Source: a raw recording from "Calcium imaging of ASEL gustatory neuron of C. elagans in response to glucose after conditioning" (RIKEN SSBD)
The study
Adult worms were kept overnight on NaCl-free plates with 100 mM glucose (conditioned) or without it (naive), then held in a microfluidic device while glucose at the nose was stepped. The groups are naive wild type, conditioned wild type and conditioned unc-13(e51), a mutant defective in synaptic transmission.

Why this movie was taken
It is one recording of several from the naive wild-type control group. It shows the head of one adult expressing the FRET calcium indicator YC2.60 in ASEL. The panels show one field: CFP (left), YFP (middle, same grey scale, gamma 0.65) and YFP/CFP ratio (right; blue 1.5 or less to red 3.0 or more, higher with more calcium; brightness follows total fluorescence). There are 241 frames over about 131 s (mean 0.545 s per frame), at 0.4 µm per pixel. Glucose is 15 mM, then 0 mM from about frame 101 (55 s), then 15 mM from about frame 201 (109 s); switch frames are inferred from the protocol. Images are background-subtracted and smoothed, with no correction for motion, bleaching or bleed-through. Movement and focus change brightness, and colour at dim edges or in autofluorescent tissue is not a calcium readout. No label marks which bright spot is which structure.

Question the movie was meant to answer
Does the YFP/CFP ratio in ASEL of a naive worm change when glucose is removed or returned, and if so, when and in which direction?

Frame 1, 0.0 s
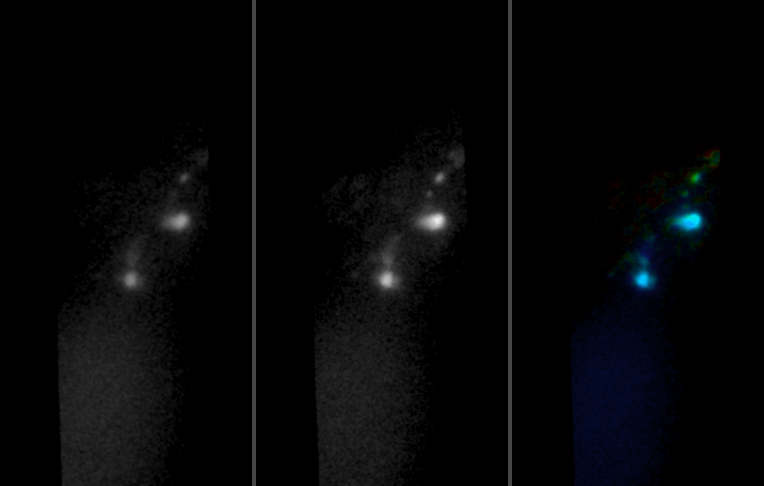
ASEL is the left member of the ASE pair of amphid taste neurons. Its dendrite runs to the nose and ends in a cilium exposed to the outside, its cell body lies by the pharynx, and its axon enters the nerve ring to synapse on interneurons. In other work, ASEL is an ON cell: a rise in NaCl raises cGMP, opens TAX-2/TAX-4 channels and depolarises the cell, and calcium enters. YC2.60 reports that calcium when calmodulin in the sensor binds it and folds, bringing CFP and YFP closer and raising YFP/CFP. Whether glucose drives ASEL, directly or through synapses from other neurons, is less clear. The unc-13 group tests the synaptic route, while this naive worm shows what happens without glucose conditioning.

Here the nose is in 15 mM glucose, before any step. Two compact bodies carry most of the sensor signal, both at a fairly low ratio, roughly 1.8 to 2, consistent with calcium at or near rest. One is probably the ASEL soma; the other could be a neurite seen end-on or another labelled cell. Fainter puncta in line with them may be parts of a neurite, but their higher ratio is unreliable at such low signal. The broad dim tissue is probably autofluorescent. One frame cannot show whether this baseline is stable.

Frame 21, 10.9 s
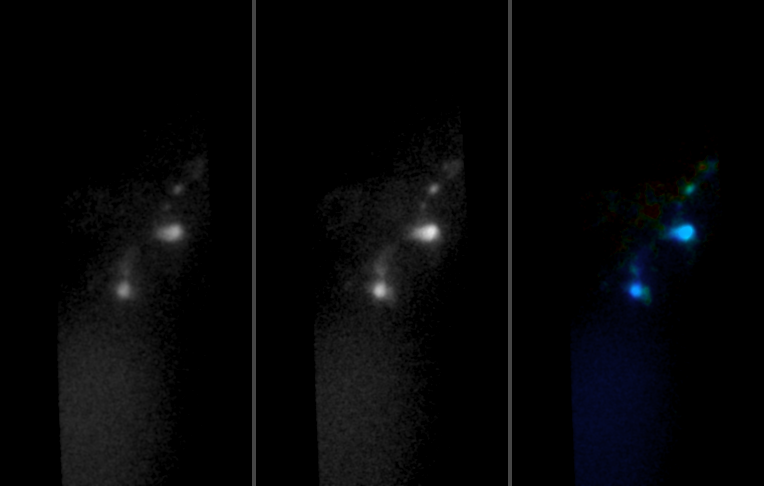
ASEL stays close to rest while glucose is held at 15 mM, with no sign of a calcium transient. The ratio in the body nearer the puncta eases by only about 0.05, barely above its flicker, while the body farther from them slips by about 0.1, from roughly 1.78 to 1.7, gradually over the first 9 s. No glucose step has occurred, so this is not a glucose response. Calcium may be relaxing, as pumps and exchangers clear it, after handling or the onset of excitation light. In the farther body CFP brightens by several per cent while YFP holds, which fits calcium leaving YC2.60 better than YFP bleaching, though a change in focus or background could contribute.

Between 9.3 and 10.9 s the bodies and puncta shift together by 2 to 3 µm, so the head moved slightly, probably by muscle contraction. The higher-ratio rim beside the lower-ratio body is dim and probably reflects motion or an overlapping structure, not local calcium entry. A response at 55 s must stand out from this slightly wandering baseline.

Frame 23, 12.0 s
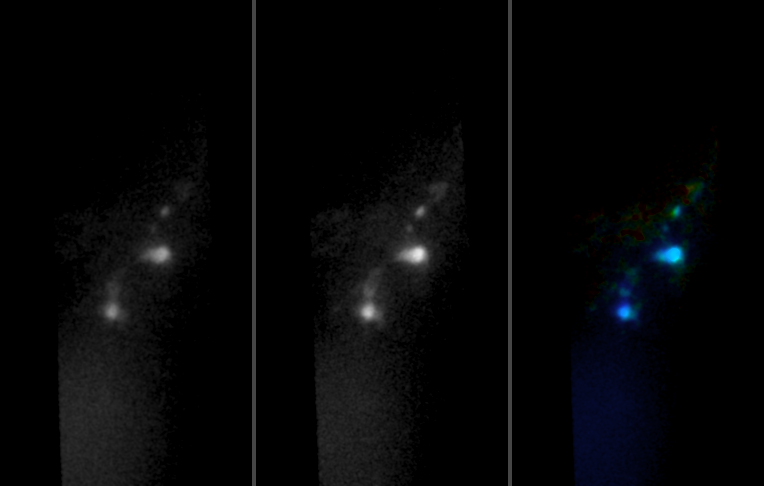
The worm slides its head back while ASEL's calcium stays near baseline. Both bright bodies and the puncta shift together by about 10 µm, more than one body width, roughly along the puncta line and away from its far end, while the spacing between the bodies is nearly unchanged. The head therefore slides as a unit rather than bending at this level, probably because body-wall muscle contracts or the animal slips in the channel. It moves farther in the first half second than in the second. If the puncta lie toward the nose, as a dendrite would, this is a withdrawal.

The two bodies keep nearly the same ratio throughout, so neither movement nor any strain it causes is accompanied by a clear calcium transient. The higher-ratio rim beside the lower-ratio body fades as the head moves, supporting a motion or overlap origin.

The faint haze around the neuron moves with it, and the front of the broad dim area shifts back by a similar distance, so much of that area is worm tissue, probably autofluorescent gut.

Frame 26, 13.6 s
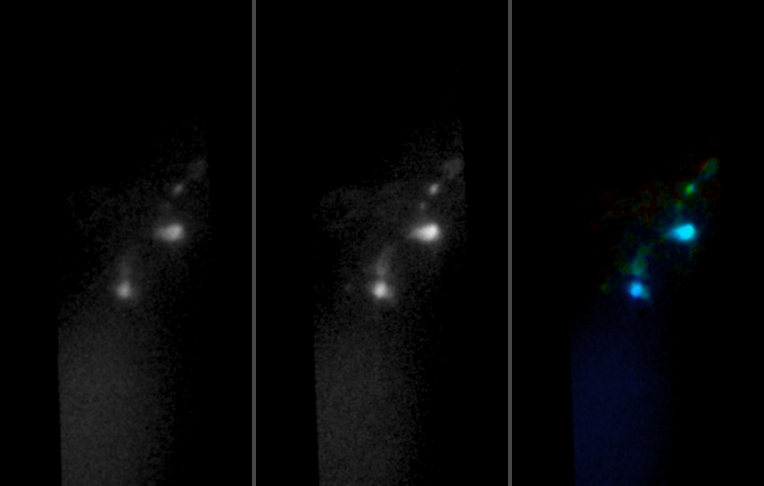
ASEL's head region now slides back the way it came, and the sensor ratio creeps up slightly without any glucose step. The two bodies and the puncta hold still for the first half second, then advance together along the puncta line, fastest between 12.6 and 13.1 s. Their spacing stays nearly fixed, so body-wall muscle probably moves the head as a unit, although slip in the channel would look similar.

Both bodies rise by only about 0.06 to 0.07, once movement begins, and the nearest bright punctum rises too. In the farther body CFP dims slightly while YFP edges up, as YC2.60 would do if calcium rose a little; in the nearer body both channels dim, CFP more. A shared change during movement could also come from focus or uneven background, so I would not call it an ASEL response. It shows that the baseline can wander upward as well as downward before glucose is removed.

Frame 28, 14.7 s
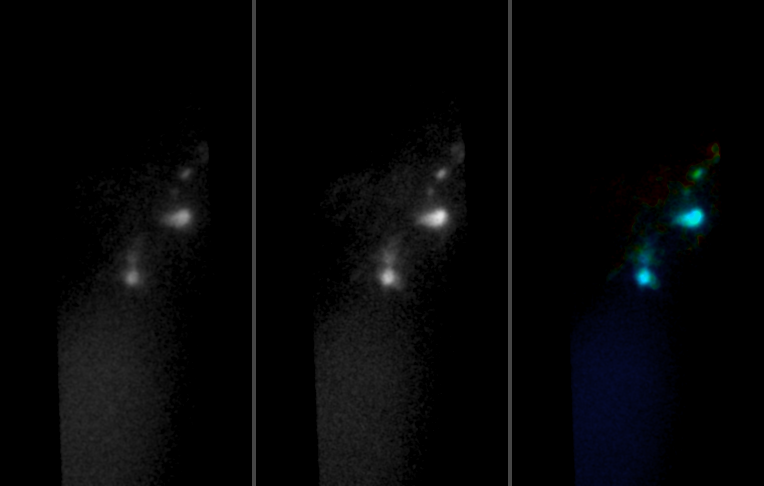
ASEL's sensor ratio keeps edging up as the head continues to slide, still in 15 mM glucose, so this is not a response to a glucose step. The body farther from the puncta rises by about 0.06, mostly in the first half second, while the nearer body hardly changes. Together with the previous climb, this recovers the early fall. Bleaching is irreversible and so cannot by itself explain both directions.

A small rise in resting calcium is possible, for instance if neural activity accompanies the movement. However, in the farther body CFP dims strongly and YFP dims a little too, so a change of focus or background during movement contributes. The nearest punctum only flickers.

Both bodies and the puncta advance along the puncta line, slightly faster in the second half, with the spacing between the bodies nearly unchanged. This again fits the head moving as a unit, through muscle contraction or slip in the channel.

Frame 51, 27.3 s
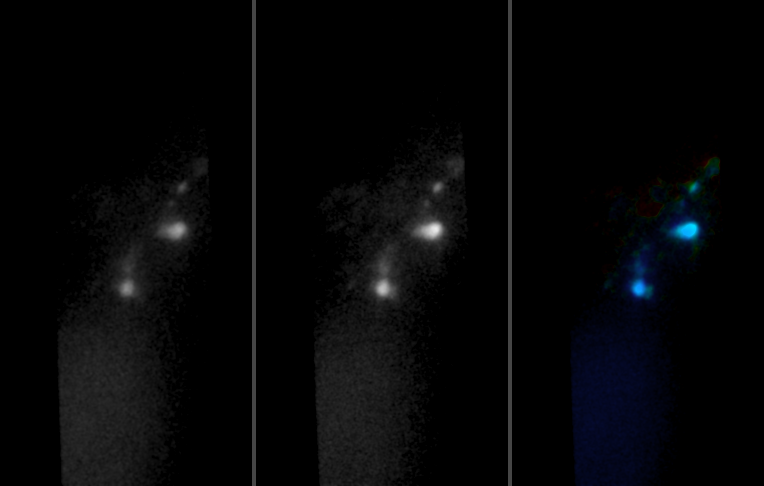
ASEL's baseline peaks briefly and then subsides, with glucose still at 15 mM. Both bright bodies complete their climb at about 15.3 s, reaching roughly 1.93 and 1.89, some 0.15 above their resting level, then decline over the next 4 to 5 s. By 19 s they are back near 1.8 and 1.75, and they drift to about 1.8 and 1.7 by 27 s, slightly lower in the farther body. The nearest punctum is also raised around 16 s, although its dim signal is less reliable.

This is no response to a glucose step. It could be a small spontaneous calcium transient, cleared by pumps and exchangers: at 17 s the head is back near its starting position, yet both ratios are still raised, with CFP slightly dim and YFP slightly bright. At the peak itself, however, CFP dims without a clear gain in YFP, so focus probably contributes.

The head advances a little more until about 15.5 s, slides back along the puncta line until about 21 s, then makes only small movements, with the body spacing nearly kept. YFP in both bodies holds, so bleaching does not explain the decline.

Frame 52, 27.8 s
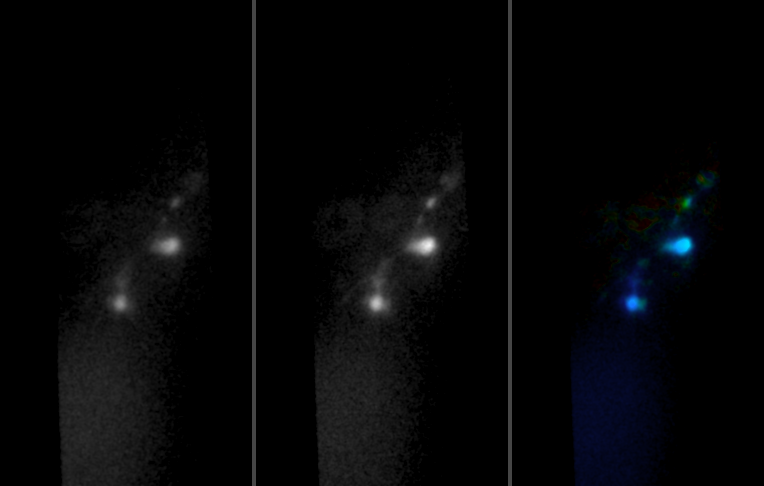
ASEL stays near its resting calcium while the head makes another quick slide, well before glucose is removed. Both bright bodies and the puncta move together by nearly one body width within half a second, away from the far end of the puncta line as at 12 s. The spacing between the bodies is unchanged, so the head again moves as a unit, probably through body-wall muscle contraction, although slip in the channel would look the same.

The nearer body keeps its ratio and the farther one dips only slightly, too little in one step to separate from frame-to-frame flicker. As at 12 s, a fast displacement brings no immediate calcium rise in either body. The punctum's edge shifts to a higher ratio without matching change in the bodies, so motion or poor channel overlap is likelier than local calcium entry.

The haze beside the farther body now looks more like a strand pointing toward the nearer body, possibly a neurite, but a focus change could also reveal it.

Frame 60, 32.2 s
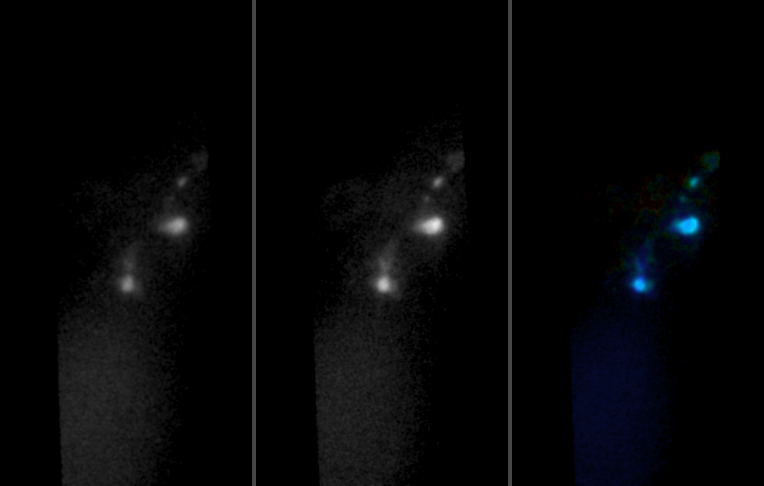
ASEL remains near resting calcium in 15 mM glucose while the head reverses its last slide. The bright bodies and puncta drift slightly farther from the puncta's far end until about 28.9 s, then turn and advance toward it, fastest around 29.5 to 30 s and slowing afterwards. The bodies keep their spacing, so the head again moves as a unit, probably through muscle contraction or slip in the channel.

The nearer body only flickers around its earlier ratio, and the farther one ends slightly higher, by less than 0.1. A small calcium rise is possible, but focus or background changing with position could do the same, especially as the bodies do not rise together. The nearest punctum alternates between higher and lower ratios without any matching change in the bodies, so low signal is likelier than local calcium entry.

The strand beside the farther body persists and travels with it, supporting a real attached structure, probably a neurite, over passing haze.

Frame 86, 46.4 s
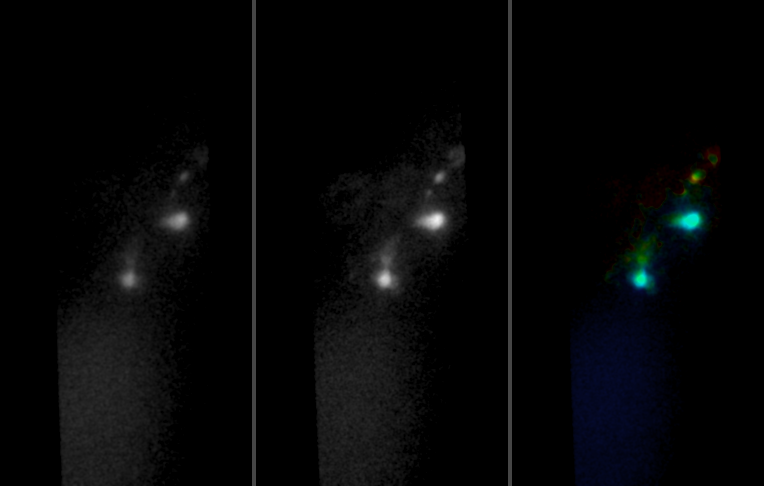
ASEL raises its calcium late in this interval, about 10 s before the inferred glucose removal, so this looks spontaneous. Through 44.2 s the bright bodies only flicker near baseline. The ratio then climbs from 44.8 s, and by about 46 s it is up by roughly 0.15 in the body nearer the puncta and 0.2 to 0.25 in the farther one. The attached strand and nearest punctum rise too, although their larger changes are less reliable in dim signal. CFP dims while YFP brightens in both bodies, the opposite changes expected when calcium folds YC2.60.

The head advances about 2 µm early on but barely moves during the rise, making displacement an unlikely cause. The broad dim area keeps its low ratio, arguing against a whole-field channel shift, and a focus change alone should move CFP and YFP in the same direction. The shared jump fits two parts of one neuron, or two co-active cells. Calcium channels opening during spontaneous depolarisation, or synaptic input, could drive it; the movie does not distinguish them.

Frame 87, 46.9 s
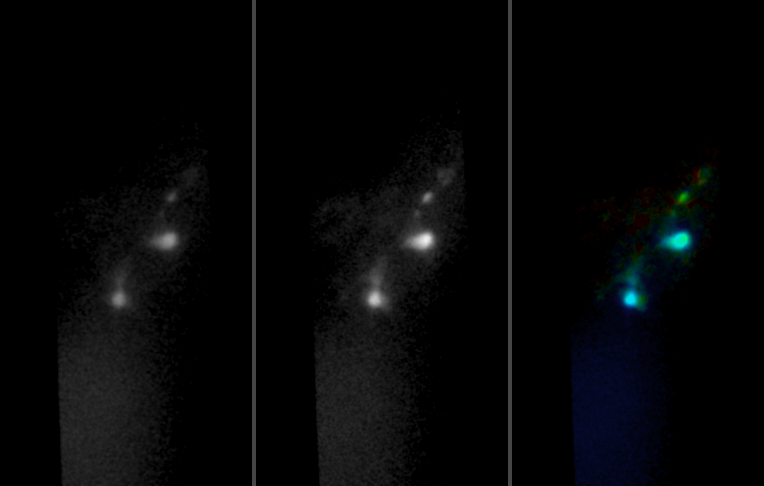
ASEL's calcium rise persists in the body nearer the puncta, which keeps its raised ratio of about 1.95, while the farther one drops by roughly 0.14 within half a second, still in 15 mM glucose. Even so, the farther body remains about 0.1 above its level before the rise. Its attached strand falls even more, and the nearest punctum dips, though both are dim. Calcium clearance could lower the ratio, but YC2.60 binds calcium tightly and usually releases it over seconds, so so quick a drop in one body, coinciding with a fast slide, probably includes a focus or overlap effect. CFP stays low and YFP stays bright in both bodies, so the rise itself is not undone by the movement.

The head slides by about 9 µm, carrying bodies, strand and puncta more than one body width away from the puncta's far end. The spacing barely changes, so it again moves nearly as a unit, probably through muscle contraction or slip in the channel.

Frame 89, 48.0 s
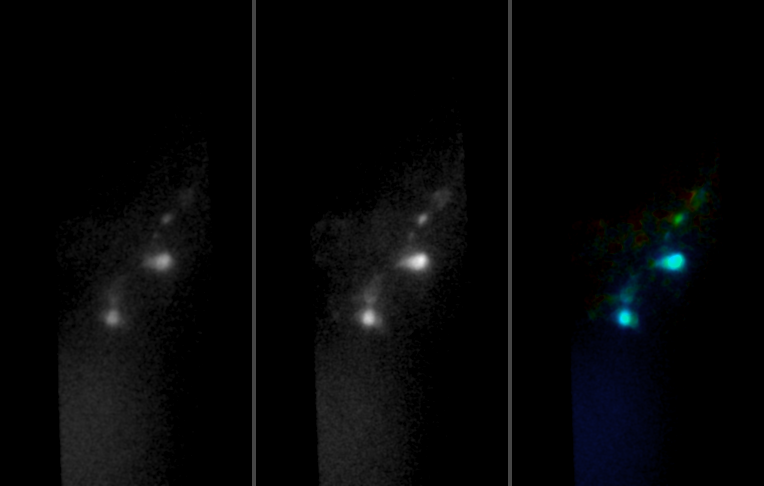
ASEL keeps a small calcium elevation as the two bodies come back into step, with glucose still at 15 mM. The body nearer the puncta eases by about 0.06, while the farther body regains about 0.05, so both read about 1.9, and the farther body's dip was brief. Both are still 0.1 to 0.15 above their level before 44 s. Pumps and exchangers may be lowering calcium slowly against some continued entry. The higher-ratio edge of the nearer body shifts and fades as it moves, so focus or channel overlap could account for changes this small between moments, but not for an elevation shared by both bodies at different head positions.

The head keeps sliding away from the puncta's far end, by a further 8 to 9 µm, fast at first and then slowing. Spacing is nearly kept, consistent with body-wall muscle contraction or slip in the channel. The glucose step, expected about 7 s later, will meet a baseline that is slightly raised.

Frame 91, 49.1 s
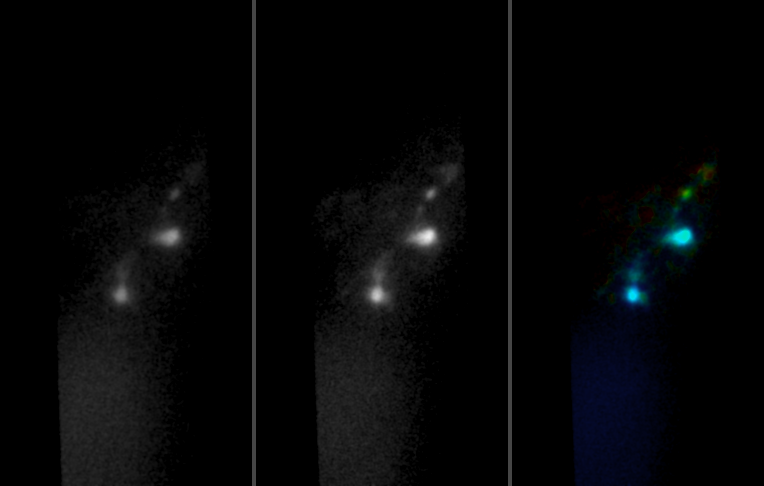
ASEL's calcium stays slightly raised as the head reverses its slide, still in 15 mM glucose. The farther body drops by about 0.06 in the first half second and then holds near 1.83, while the nearer body stays at about 1.9. Both remain roughly 0.1 above their level before the rise at 45 s. This fits slow calcium clearance after that event, but so small a change is close to flicker and could reflect focus. The attached strand dips and partly recovers, and the nearest punctum edges upward, so neither supports a coordinated calcium change.

The head barely moves at first, then advances about 10 µm, more than one body width, toward the puncta's far end, with body spacing nearly unchanged. Body-wall muscle probably drives this, although slip remains possible. The front boundary of the broad dim area advances by a similar amount, as expected of worm tissue such as autofluorescent gut. If so, the puncta would lie toward the nose.

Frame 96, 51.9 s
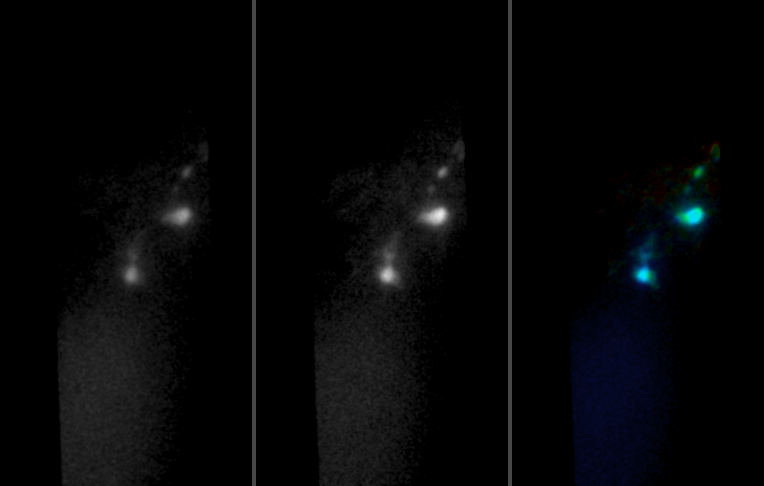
ASEL carries a slightly raised baseline into the last few seconds before glucose is expected to fall, with no new coordinated transient. The body nearer the puncta wavers around 1.9 and ends slightly lower, while the farther body holds near 1.82. Both are still almost 0.1 above where they were before the rise at 45 s, with CFP a few per cent dimmer and YFP slightly brighter than then, so that small elevation has lingered rather than ended. Weak continued calcium entry could sustain it. The nearest punctum falls, and the attached strand shows no clear trend.

The head keeps advancing along the puncta line, by nearly 10 µm in total: quickly in the first half second, with a near pause, then more slowly. Body spacing barely changes, consistent with body-wall muscle moving the head as a unit, or slip in the channel. A fainter bead becomes clearer between the nearer body and the nearest punctum, supporting a beaded neurite, possibly ASEL's dendrite if the puncta do lie noseward.

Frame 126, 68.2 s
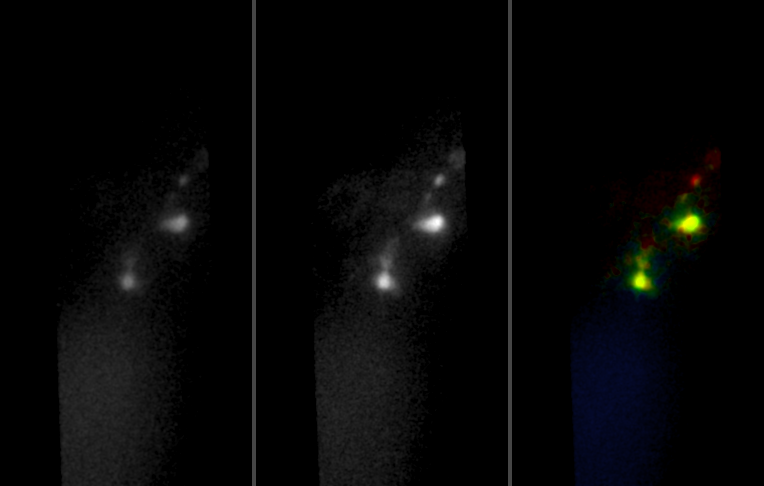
ASEL shows a large, sustained calcium rise at glucose removal. At 54.6 s the bright bodies are still near 1.9, within their recent range; at 55.1 s both jump to about 2.1, and they are half-way up by 55.7 s. By 57.3 s the body nearer the puncta reaches about 2.4 and the farther one about 2.7. The nearer body then creeps higher unevenly, to about 2.5 to 2.6, while the farther one eases slightly, so both end near 2.6.

CFP dims by 15 to 20 per cent while YFP brightens by 15 to 25 per cent, as expected when calcium folds YC2.60. The head slips back about 5 µm, but only after the rise has begun, then stays nearly still while the ratio remains high, and the broad dim area keeps its low ratio, so neither motion nor a field-wide channel shift explains it. This dwarfs the small rise at 45 s.

Three other naive worms in the dataset rise at the same point of the protocol, so the response is locked to the switch. Glucose loss probably depolarises the neuron and lets calcium in, through its own sensory pathway or by altered synaptic input; flow or osmolarity changes remain possible. A conditioned unc-13 mutant also rises then, which favours a route that does not depend on normal synaptic release, although this naive worm cannot test it. The plateau may reflect continued entry, for instance through the L-type channel EGL-19, which amplifies ASEL's NaCl responses in other work [PMC6401061]. The strand and nearest punctum also rise, but are dim.

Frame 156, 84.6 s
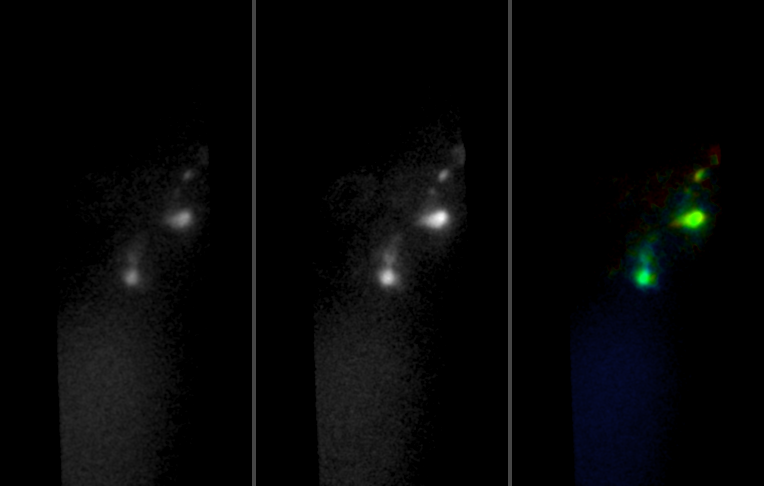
ASEL's calcium response to glucose removal is now decaying although glucose is still expected to be absent, so the neuron appears to adapt rather than signal low glucose at a fixed level. Both bright bodies hold near 2.5 to 2.6 until about 71 s and then fall. The farther one drops faster and steadily, to about 2.45 by 74 s, 2.3 by 79 s and 2.2 to 2.25 by 84 s; its still lower value in the last frame is an isolated flicker-like dip. The nearer one eases only to about 2.4. Neither has returned to baseline.

Calcium entry is probably waning as the sensory pathway adapts or synaptic drive fades, letting pumps and exchangers lower cytosolic calcium. Sensor release alone, usually over seconds, is unlikely to set so gradual a decline.

The different rates suggest compartments of one neuron clearing calcium differently, or two separate cells. In the related neuron ASER, the axon's calcium rises and falls faster than the soma's [PMC5224993]. YFP bleaching alone cannot explain the fall, because CFP recovers as YFP dims, most clearly in the farther body. The dim strand and nearest punctum also fall, while the head makes only small shifts, so movement is an unlikely cause.

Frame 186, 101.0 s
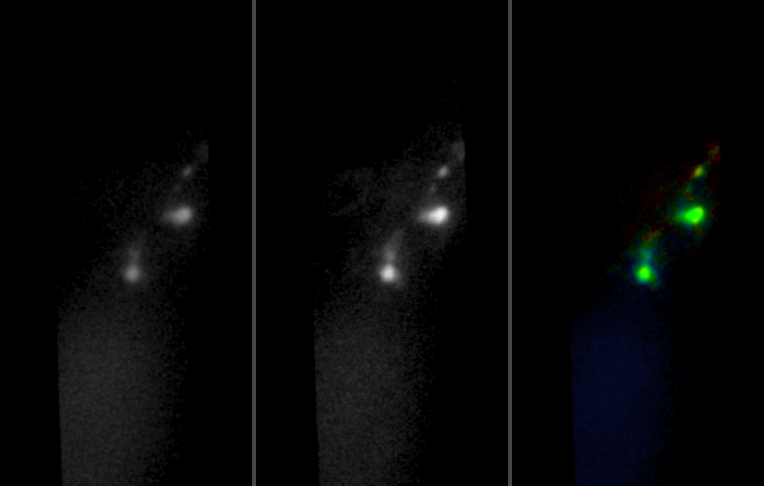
ASEL's decay has slowed to a partial plateau, with calcium still raised some 45 s after the inferred glucose removal. The body nearer the puncta hardly changes, wavering around 2.35. The farther body is back at about 2.25 just after 85 s, sinks to about 2.1 between 89 and 95 s, then climbs to about 2.3 by 100 to 101 s, where it meets the nearer one. Both stay well above baseline.

The farther body's late climb looks like a renewed small calcium rise: CFP dims while YFP brightens by several per cent, and the attached strand rises in the same seconds, so focus alone is an unlikely cause. For most of the interval the farther body stays 0.2 below the nearer one, so the difference between them was real, but it is not fixed. Adaptation also looks incomplete. YC2.60 should release calcium within seconds, so a signal lasting this long probably reflects continued entry roughly balancing pumps and exchangers, through sustained sensory drive or synaptic input, with entry fluctuating locally.

The head drifts about 4 µm toward the puncta's far end and partly back, and the broad dim area keeps its low ratio, so a field-wide channel shift is unlikely. Glucose return at about 109 s will therefore start from this raised level.

